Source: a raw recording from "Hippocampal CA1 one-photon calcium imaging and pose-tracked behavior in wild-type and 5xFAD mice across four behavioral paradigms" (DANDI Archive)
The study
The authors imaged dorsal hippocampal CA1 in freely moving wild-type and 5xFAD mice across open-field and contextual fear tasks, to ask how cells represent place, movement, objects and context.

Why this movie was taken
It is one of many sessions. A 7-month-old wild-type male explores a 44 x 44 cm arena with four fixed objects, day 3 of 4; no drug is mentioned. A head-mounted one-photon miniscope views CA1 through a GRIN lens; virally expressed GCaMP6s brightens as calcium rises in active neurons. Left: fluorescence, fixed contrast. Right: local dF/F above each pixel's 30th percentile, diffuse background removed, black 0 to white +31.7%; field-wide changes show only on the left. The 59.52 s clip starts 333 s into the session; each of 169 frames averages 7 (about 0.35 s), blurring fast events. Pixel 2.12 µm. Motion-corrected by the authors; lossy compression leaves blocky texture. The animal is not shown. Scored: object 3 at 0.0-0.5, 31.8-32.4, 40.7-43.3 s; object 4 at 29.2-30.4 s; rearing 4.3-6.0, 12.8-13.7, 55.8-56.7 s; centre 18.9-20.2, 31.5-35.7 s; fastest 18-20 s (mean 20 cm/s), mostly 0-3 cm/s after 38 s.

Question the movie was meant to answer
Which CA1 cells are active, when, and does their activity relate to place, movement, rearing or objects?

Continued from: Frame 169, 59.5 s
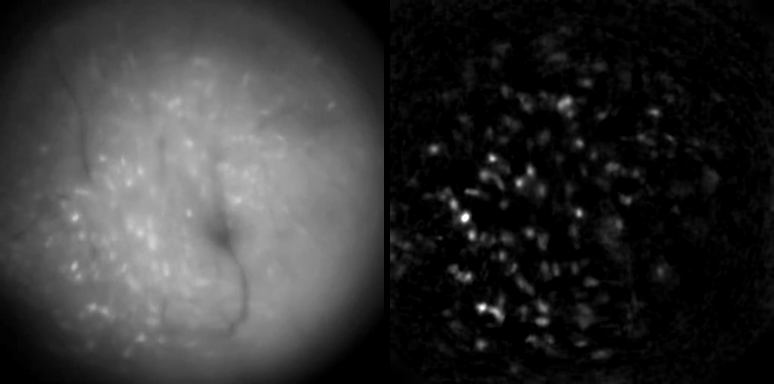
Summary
CA1 pyramidal cells fire in bursts, calcium enters, and GCaMP6s brightens, then fades over a second or more. Throughout this minute, CA1 kept many neurons active but repeatedly changed which ones. Some cells flared and faded within a few seconds, while others stayed bright for longer, probably by firing repeatedly. Activity rose broadly during the first two scored rears (peaks at 5.3-5.7 and about 13.5 s), before object 4 contact (28.3-29.1 s), during the last object 3 visit (peak near 42 s), at 46.8 s with no scored rear or visit, and more weakly before the third rear (about 53.5 s). During the fast run, the strongest cells lost about half their signal by 19.8 s while the whole field brightened by about 5%, then a new set of separate cells appeared by 21.6 s. The active set changed again around the centre visit (31.5-35.7 s). As the mouse slowed, an edge chain stayed active to 40.4 s, but turnover continued to the end. Raw surges covered the whole field and sometimes fell faster than single cells fade, so head movement or a focus shift probably adds to them.

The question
Partly. The movie shows which cells are active and when: the active sets at 0.0, 9.6, 29.1, 40.4 and 59.5 s differ clearly, and cells light on both sides of the vessel. It does not establish what drives them. The first two rears came with broad rises, but raw fluorescence was already climbing a second before the first, and the third rear followed a weaker rise that was already fading. Another session of this mouse and one of another mouse also show slightly more activity during rears on average, so a modest link to rearing or the alert state around it is likely. Recruitment by 29.1 s preceded object 4 contact, so touch did not start it; recruitment around 41 s began with object 3 contact but may reflect place or slight tilt. Field-wide fluorescence tends to be higher when this mouse moves faster, whereas the amount of separate cell activity does not follow speed. Field-wide changes of several percent also occur in another mouse that barely moves, so they are not simply locomotion. Place cannot be tested without position and repeated passes; single visits cannot separate objects from location.

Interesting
First, part of the pattern at 2.5-3.6 s, just after an object 3 visit, returns at 37-39 s, just before another: about seven of 36 sites match, against none to four in most other periods. A compact mid-field cell among them is strong at 0.0 s and again at 40.4 s; a close neighbour, not the same cell, is active at 21-30 s. These cells could encode the place beside object 3 or its approach. Confidence is low to moderate: the overlap is partial, the visit at 31.8 s gave no clear match, and that cell faded during the later contact. Align traces to position, heading and all visits, then move the object.

Second, neighbouring cells are sometimes active together, as in the edge chain at 40.4 s. Across the movie, signals are correlated only within about 25 µm, one or two cell bodies, so overlapping light is the simplest cause. Two-photon imaging in freely moving mice found no clustering of CA1 place cells by field position (PMC12933062). Extract cells with background modelling and confirm with two-photon imaging.

Third, broad recruitment began before the third rear and also occurred at low speed. It could reflect arousal, preparation or clustered ripples. In head-fixed mice, arousal changes during immobility recruit a subset of CA1 place cells (PMC13400744). Confidence is low to moderate because of tilt. Record head acceleration, pupil size and hippocampal field potentials across many events.

